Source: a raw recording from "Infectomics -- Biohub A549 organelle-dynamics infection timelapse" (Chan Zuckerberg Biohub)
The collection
Live A549 human lung adenocarcinoma cells carrying fluorescent reporters were imaged in 3D over time on Mantis, a combined label-free and light-sheet microscope, under three conditions: uninfected, Zika virus and dengue virus (each virus at MOI 5). Each condition has 81 fields from one well with this marker.

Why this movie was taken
It is one field of the Zika well (B4), not chosen for what it shows, and it may be uneventful. Left panel: fluorescence, green = CAAX-mScarlet (plasma membrane), magenta = H2B-IFP (nucleus). Right panel: label-free phase of the same field, one plane. No channel reports which cells are infected. 0.260 µm per pixel; 11 frames, 120 min apart, from 5 to 25 h after infection (taking the archive's 'hours post perturbation' as the first frame). Fluorescence is the archive's projection, which may not span the cells' whole depth, reduced in size, with gamma 0.7 and fixed contrast; the brightest parts can saturate. Bleaching, drift and focus are not corrected. Fields of one well can overlap, so they are not independent replicates.

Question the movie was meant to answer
Do the shape, membrane, nuclei, number or label-free texture of cells in a Zika-exposed well change between 5 and 25 h, and if so, how and when?

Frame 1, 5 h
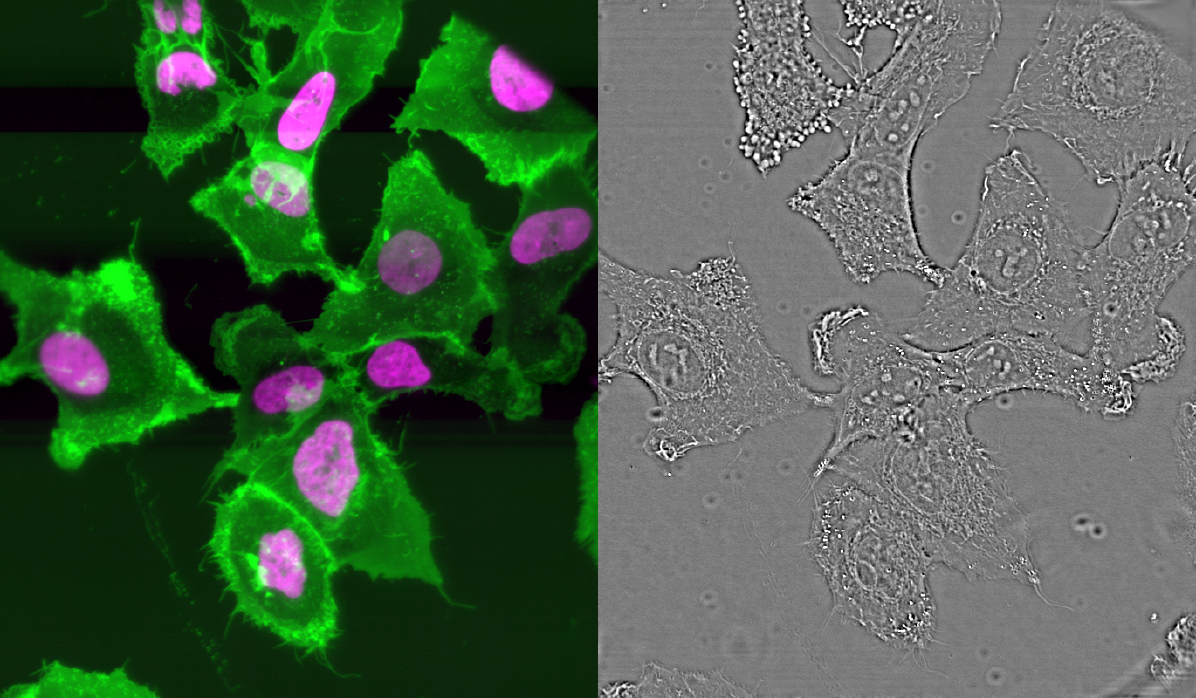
These A549 cells, a motile lung adenocarcinoma line, are still well spread at 5 h, and most look healthy. CAAX-mScarlet marks the plasma membrane through its lipid anchor, and H2B-IFP marks chromatin. Fine spikes fringe many cells, and cells near the centre of the cluster push out thick, folded ruffles, clear in phase and traced by membrane signal, which suggests active actin-driven protrusion. Faint membrane strands on bare substrate are probably left by cells that moved away. Most nuclei are smooth interphase ovals with nucleoli visible in phase. Membrane signal over some nuclei may be internal membrane or surface folds stacked by the projection. A coarse granular mass lies where two central cells meet, beside the largest nucleus.

Not every cell is typical. One has a small H2B body beside its nucleus, probably a micronucleus, a common chromosome-segregation error in cancer lines. A contracted cell or pair at the cluster's upper edge is covered in ring-like membrane blebs and holds compact, bright chromatin, a crescent beside two smaller bodies. It may be a pair just out of mitosis, though stress is possible.

In other work, Zika enters by endocytosis, then replicates on perinuclear ER membrane; in Vero cells viral RNA was not detected in the cytoplasm until 8 h and perinuclear factories formed from 12 h (PMC5915449). At 5 h little visible change would be expected, and no marker identifies infected cells.

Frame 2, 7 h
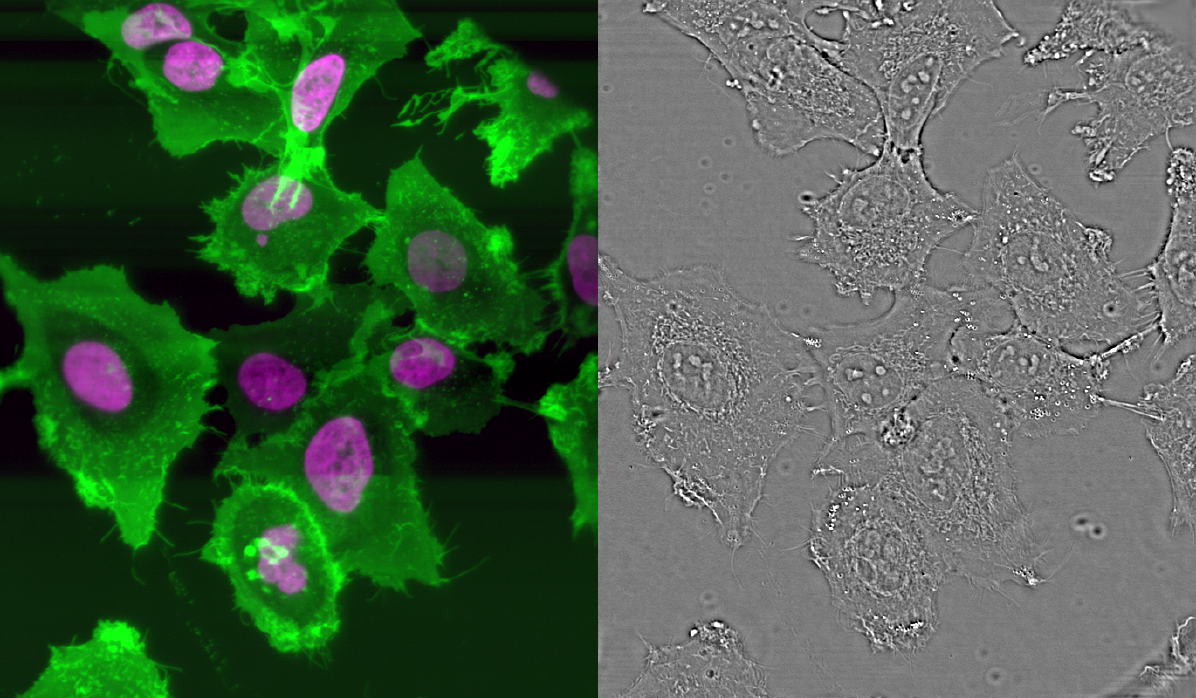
The cells are still mainly crawling and remodelling their edges, with no clear mitotic figure or death. The central cell's folded ruffle has given way to a broad, thin lamella that reaches its neighbours. The large cell to its left has lost its bright ruffled mass and tapers into a tail. Probably actin protrusion and adhesion are turning over, as in motile, uninfected A549. The upper-right cell has pulled in, leaving branched, fibre-like extensions; its small H2B patch may be incomplete capture by the projection.

The micronucleus persists beside its nucleus, and that cell is now joined to its upper neighbour by a thick membrane-rich contact with fingers over the nucleus. The lowest cell of the cluster shows brighter ring-like membrane over its lobed nucleus, possibly vesicles or folds.

At the upper edge, the blebbing pair has been replaced by well-spread, smooth-edged cytoplasm with two oval nuclei of about 150 µm² each. If these are the same cells, they have behaved like daughters respreading in early G1, when blebbing stops and chromatin decondenses; mitosis itself was not recorded. No Zika effect is evident.

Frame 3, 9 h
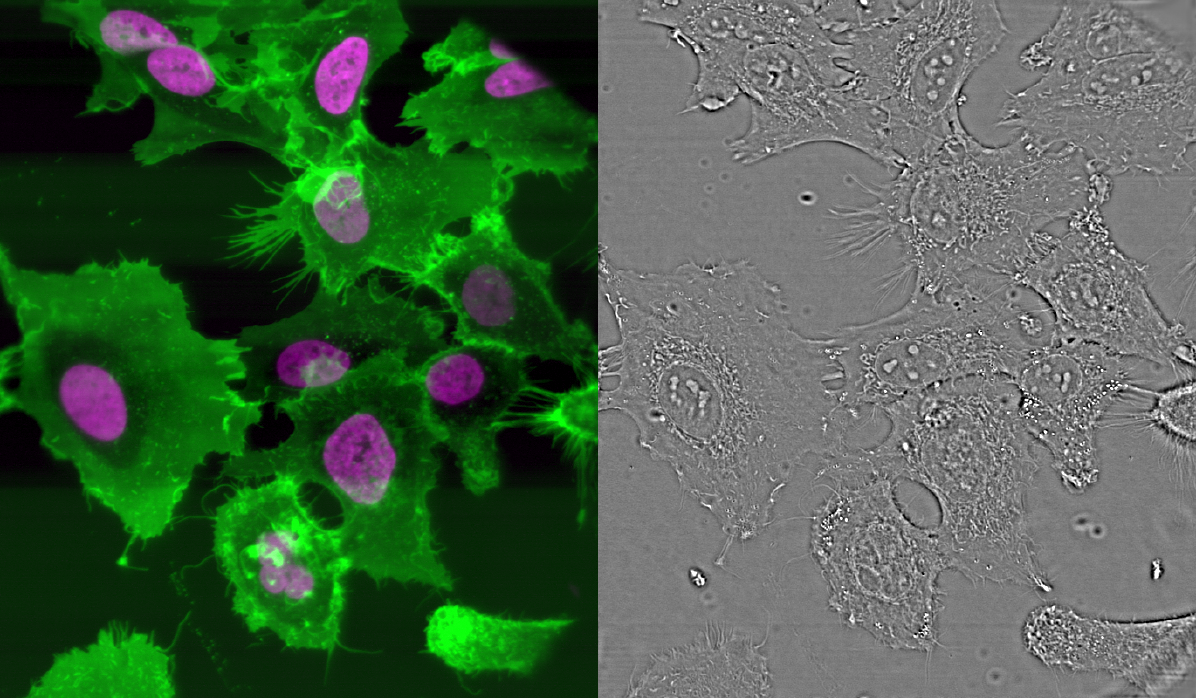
The cells are still migrating and trading contacts, with no clear Zika effect. The cell that had the micronucleus has moved toward its right-hand neighbour: its nucleus shifted, a thin lamella spread ahead, and a brush of long retraction fibres marks where its rear let go. The neighbour narrowed and shifted away, perhaps through contact inhibition. The cell keeps its membrane-rich contact with the cell above, now a mesh over half the nucleus. Its micronucleus is no longer resolved; it may be hidden against the nucleus, so its loss is not shown.

Membrane patches over nuclei shift as cells move, lost from one central nucleus and gained by another where a neighbour overlaps it, which favours surface overlap. The lowest cell keeps its membrane rings and lobed nucleus as a gap opens beside it.

The upper-right cell has respread. At the right edge, a compact, smooth-bordered cell with radiating fibres may be rounding for mitosis or detaching; no chromosomes are visible to decide.

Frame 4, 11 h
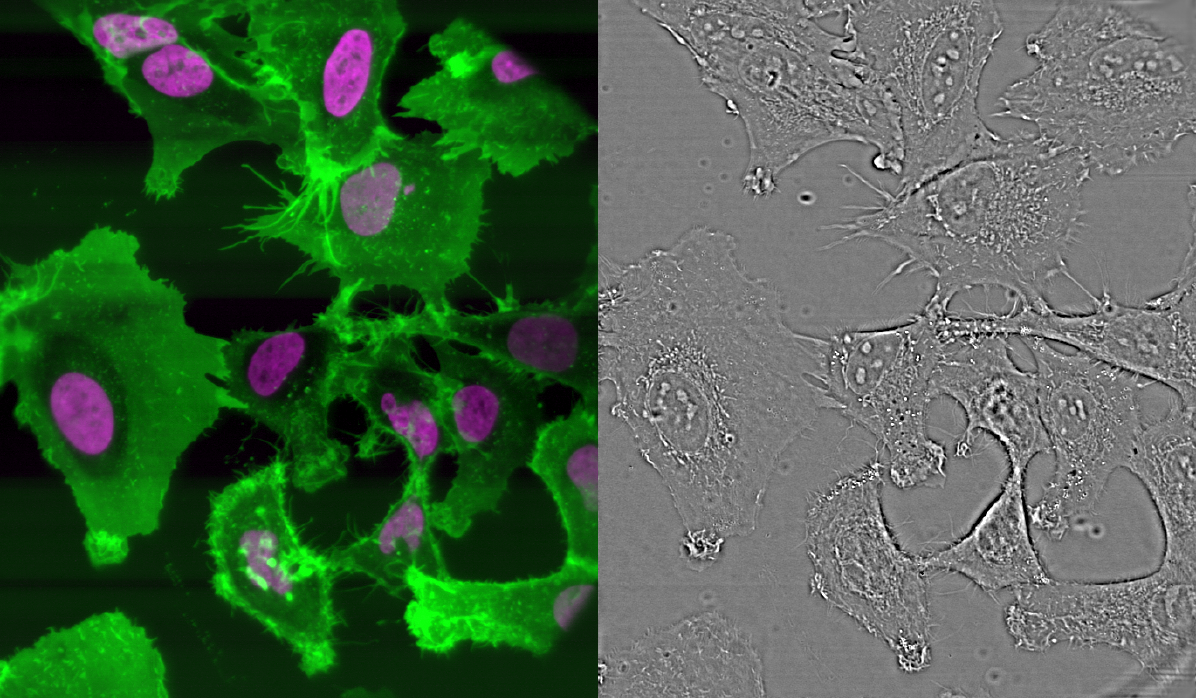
At least one cell has probably divided. The large central cell with one big, smooth nucleus, likely in G2 at 9 h, is gone, and two smaller cells occupy its place, joined by a narrow, membrane-rich strand. Mitosis itself fell between frames, but two hours allows rounding, division and early respreading. The strand may be a late cytokinetic bridge or just a stretched contact; H2B does not visibly run through it. Both presumed daughters have irregular nuclei, one with a small protruding lobe and one deeply notched. This could be incomplete nuclear reshaping in early G1 or a segregation error, as is common in cancer lines.

The upper-central cell again shows a small H2B body beside its nucleus, so its micronucleus probably persisted. The membrane mesh has left that nucleus, supporting surface overlap. The lowest cell keeps its lobed nucleus and bright membrane bodies, so these are lasting features. At the right edge, a spread cell with an interphase nucleus now lies near the compact cell's place; if it is the same cell, it respread.

Nothing here is attributable to Zika.

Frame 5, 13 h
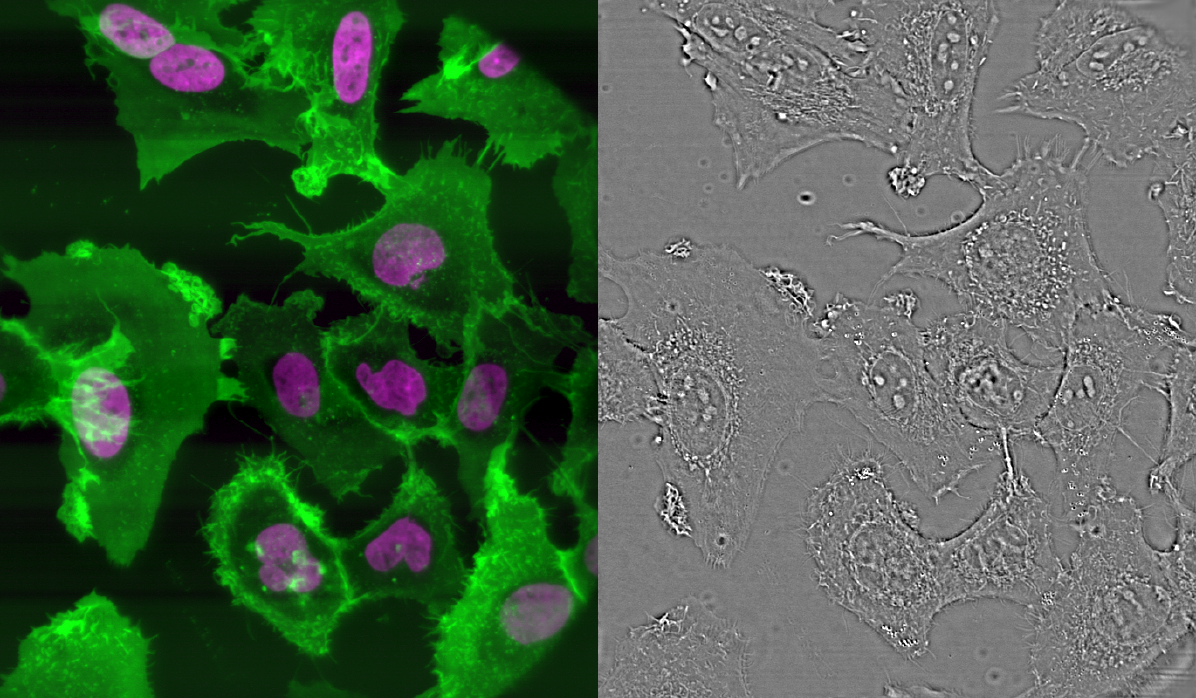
The presumed daughters are respreading and flattening after division. Their nuclei have grown to about 170 µm² each, as expected in early G1, and they share H2B signal nearly evenly, together about nine tenths of the 9 h cell's total. That supports a division and argues against grossly unequal segregation, although small errors would not show. Yet one nucleus keeps its side lobe, under a coarse granular mass, and the other its deep notch, now with a small membrane spot. Their persistence weakens my suggestion of brief post-mitotic reshaping and favours a lasting deformity of the envelope, whose cause the movie does not report. A short strand still joins the cells; phase shows parallel fibres, more like stretched adhesion than a single midbody bridge.

The lowest cell's nuclear lobes are clearer, with membrane bodies lodged between them. The upper-central cell has moved away from its brush of retraction fibres, leaving a forked tail. Granules now ring its nucleus, and small H2B fragments lie at the nuclear edge. These granules may be redistributed vesicles, not necessarily viral structures.

At the left, a neighbour's fingers overlap the large cell's nucleus while that cell ruffles at its margins. No cell is visibly dying.

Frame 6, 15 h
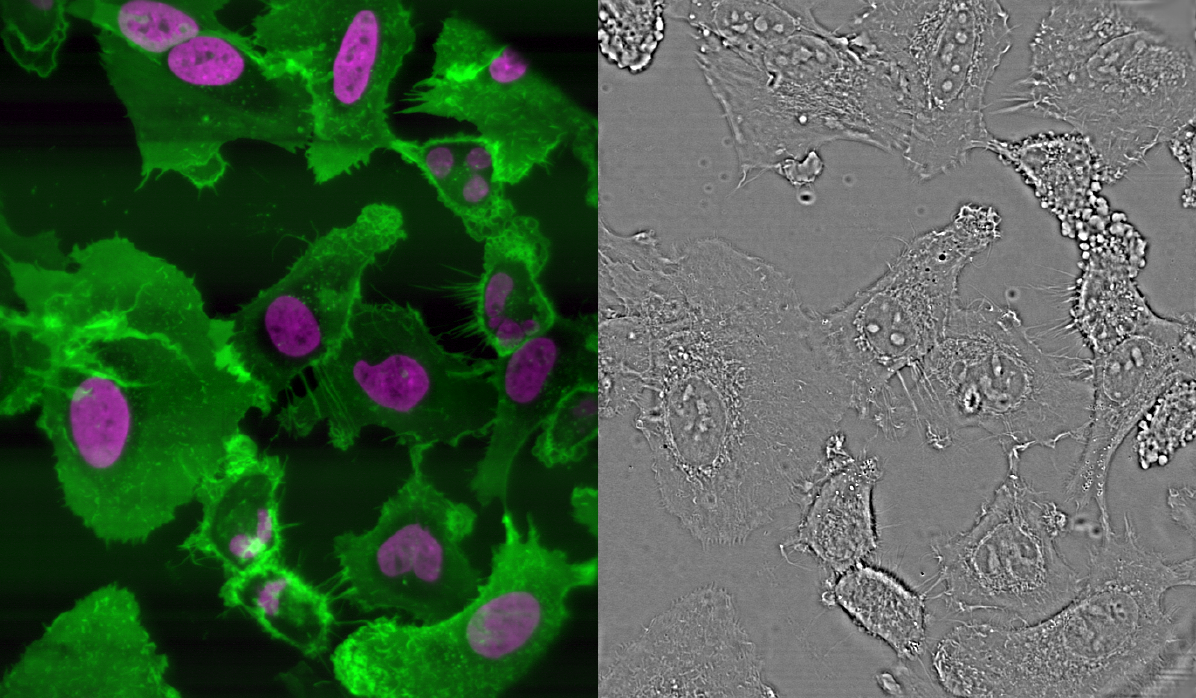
The two cells with abnormal nuclei have probably each divided and re-formed misshapen nuclei. The upper-central cell, which carried the micronucleus, is replaced by two small, blebbing cells: one holds three separate H2B bodies, the other a curved, broken nucleus. The lowest cell, with the lobed nucleus, is likewise replaced by two compact cells with small, irregular nuclei overlain by membrane signal. Probably the nuclear envelope re-formed around separate chromosome clumps, with mitosis missed between frames. Whether the chromosomes were shared unequally cannot be judged: each pair's H2B reads only about half its mother's, so the projection is probably missing chromatin in these rounded cells. Apoptosis is the main alternative, since blebbing and nuclear fragments fit both, but the H2B is not strongly condensed and long fibres still anchor the cells.

Blebbing, refractile cells also appear at the upper-left and right edges, so compaction is not confined to these pairs. The earlier presumed daughters stay spread and keep their lobe and notch, supporting lasting deformity; a refractile body sits in the lobed nucleus's recess. The cell left of centre has pulled away from its old margin, leaving retraction fibres.

Zika can drive multipolar spindles in HeLa cells (PMC5303270), but these mother cells' nuclear defects were present early, and uninfected fields of this experiment also contain multilobed nuclei.

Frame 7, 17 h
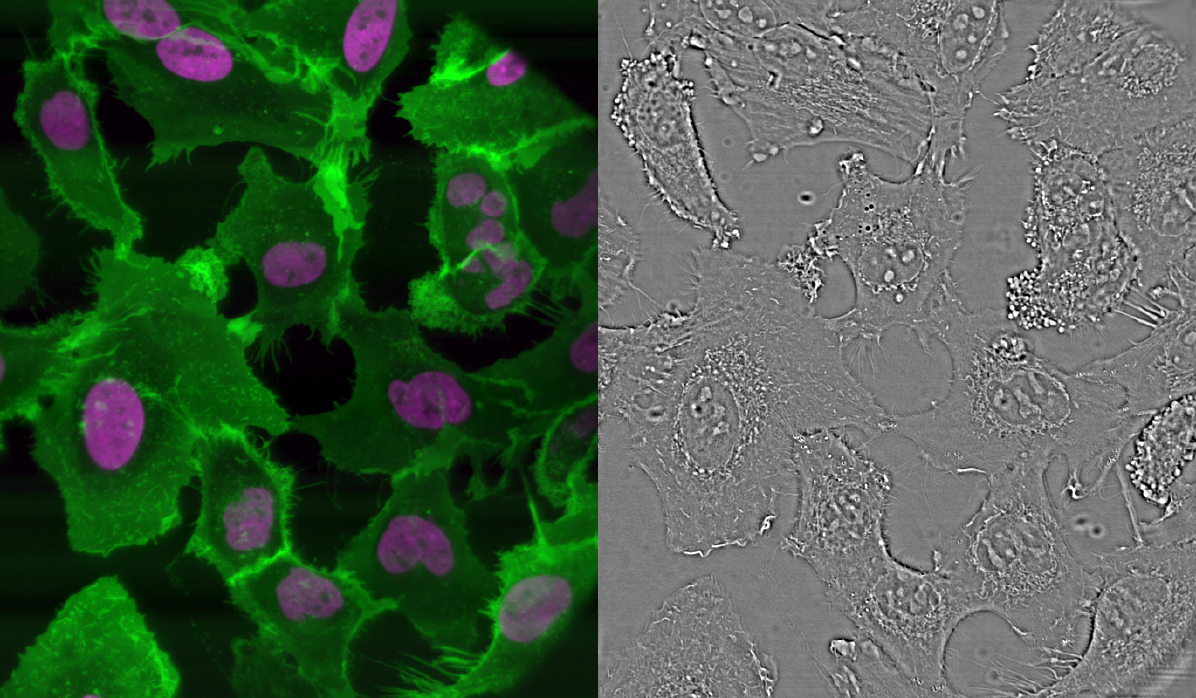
The lower compact pair are now spreading and joined along a membrane-rich border. Their nuclei are larger and fuller, near 160 µm², and phase shows internal structure again. Their H2B signals are nearly equal and together match the 13 h cell's total. That favours daughters decondensing chromatin in early G1 over apoptosis and argues against grossly unequal segregation, though both nuclei stay irregular.

The upper-right pair have drawn together under one outline, but a bright membrane arc runs between them: three rounded H2B bodies lie on one side and a lobed, partly fragmented nucleus on the other. Probably they are two closely pressed daughters that completed cytokinesis with several nuclear compartments, although a surface fold could imitate the border. Blebs persist on the lower-left side, so they may yet die.

The smooth-nucleus cell at the centre has crawled into the gap above, spreading and overlapping its upper neighbour in a bright, folded contact. A refractile cell, perhaps the blebbing one from the upper-left edge, is elongated with an intact nucleus, so blebbing need not mean death. The earlier lobed and notched nuclei persist; the refractile body beside the lobed one has moved out of its recess to the cell's edge. Nothing is specific to Zika.

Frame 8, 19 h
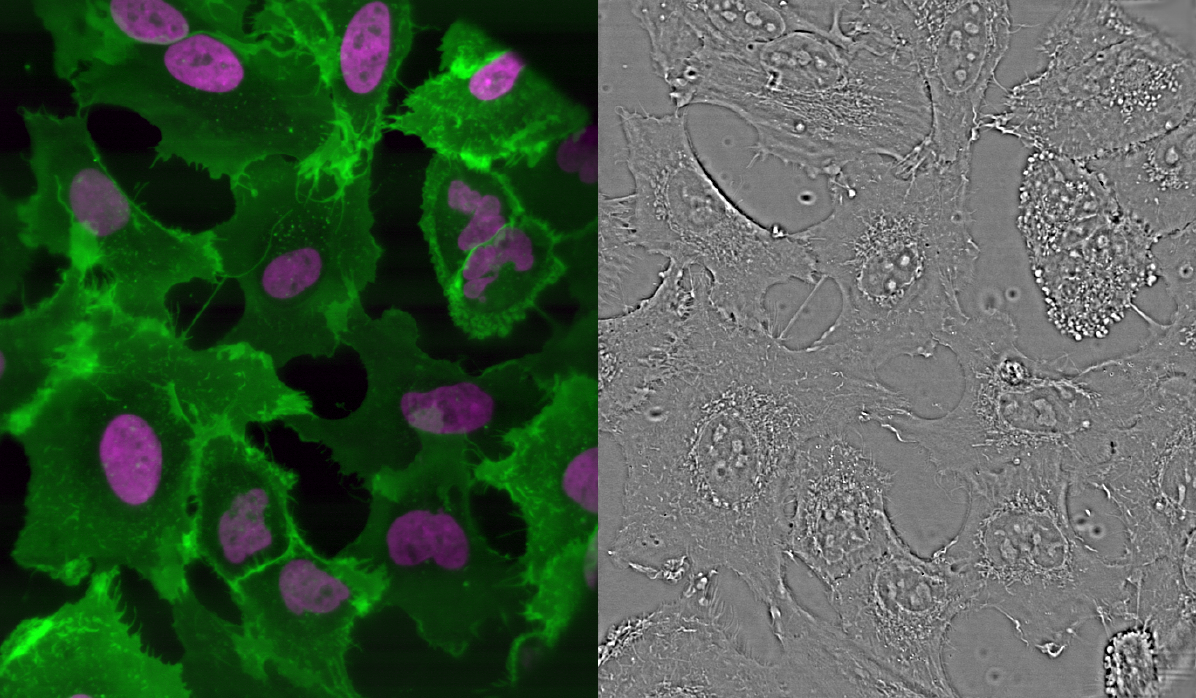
The two cell pairs that probably came from division are recovering, though their nuclei remain abnormal. The lower pair stays joined at a membrane-rich border, and the upper partner's nucleus is now more deeply scalloped, so two more hours of spreading have not rounded it. In the upper-right pair, the membrane arc still runs between two lobed H2B clusters. The clusters carry about equal H2B, together matching the nucleus seen in the upper-central cell at 13 h, as expected if they are sisters with a full but oddly packaged chromosome complement. The separate bodies seen earlier now touch, forming lobed clusters. The pair's large blebs have shrunk to a beaded rim, which argues against progressing apoptosis.

The refractile upper-left cell has flattened into a broad lamella, its nucleus widening as it spreads, so its compaction was reversible. The large left cell has spread against the lower pair. At the lower right, a compact, refractile cell lies near where a spread cell was, perhaps the same cell rounding for mitosis or detaching; its H2B is too faint to decide.

Gaps are closing by spreading, with no clear Zika effect.

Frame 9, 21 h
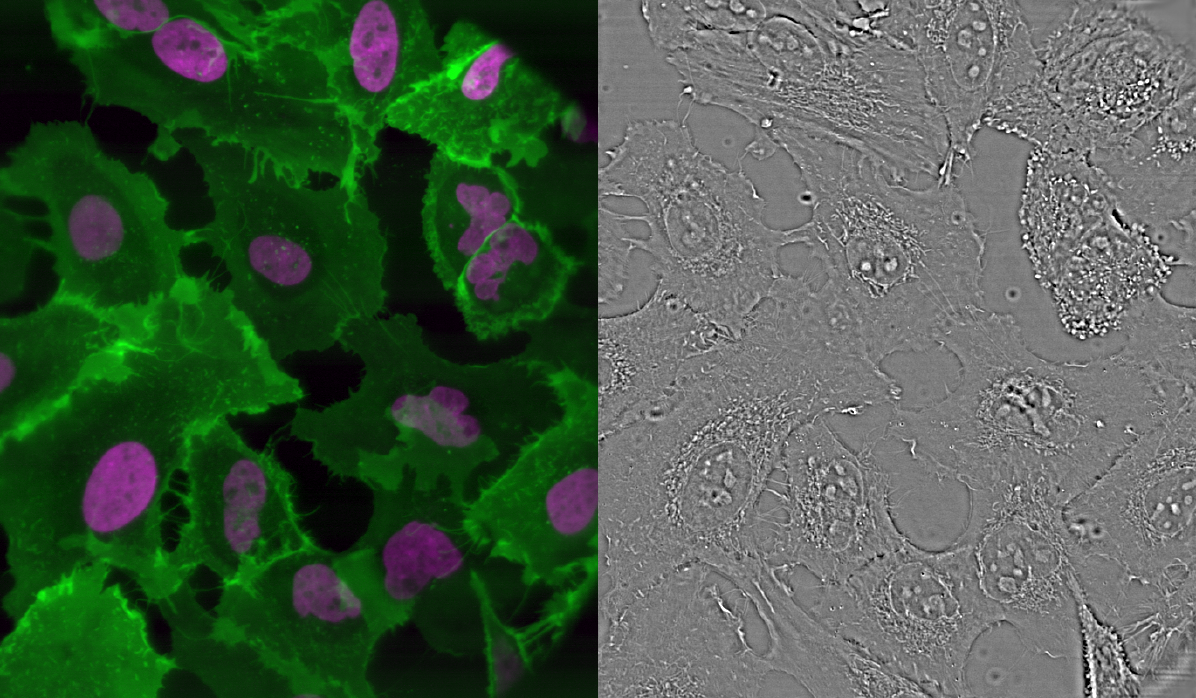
The pair at the upper right stays pressed together as two daughters: the membrane border persists between their lobed H2B clusters, which still carry about equal signal, and phase shows a dark cleft where that border reaches the cell edge. Both cells remain granular and beaded but are not shrinking, so they seem to be surviving with misshapen nuclei.

The lower pair is still flattening. The upper partner has pulled partly away from the large left cell, leaving membrane threads across the gap, probably contacts stretched as both cells contract. Its nucleus is longer and less scalloped, so nuclear shape can still change with spreading and tension. One of the 11 h daughters goes the other way: its nucleus is more deeply lobed, with membrane overlying one side and dark folds in phase where granular material now lies against it.

The refractile lower-right cell has become narrow and tapered, favouring reversible contraction over mitosis. No cell is clearly dying, and nothing is attributable to Zika.

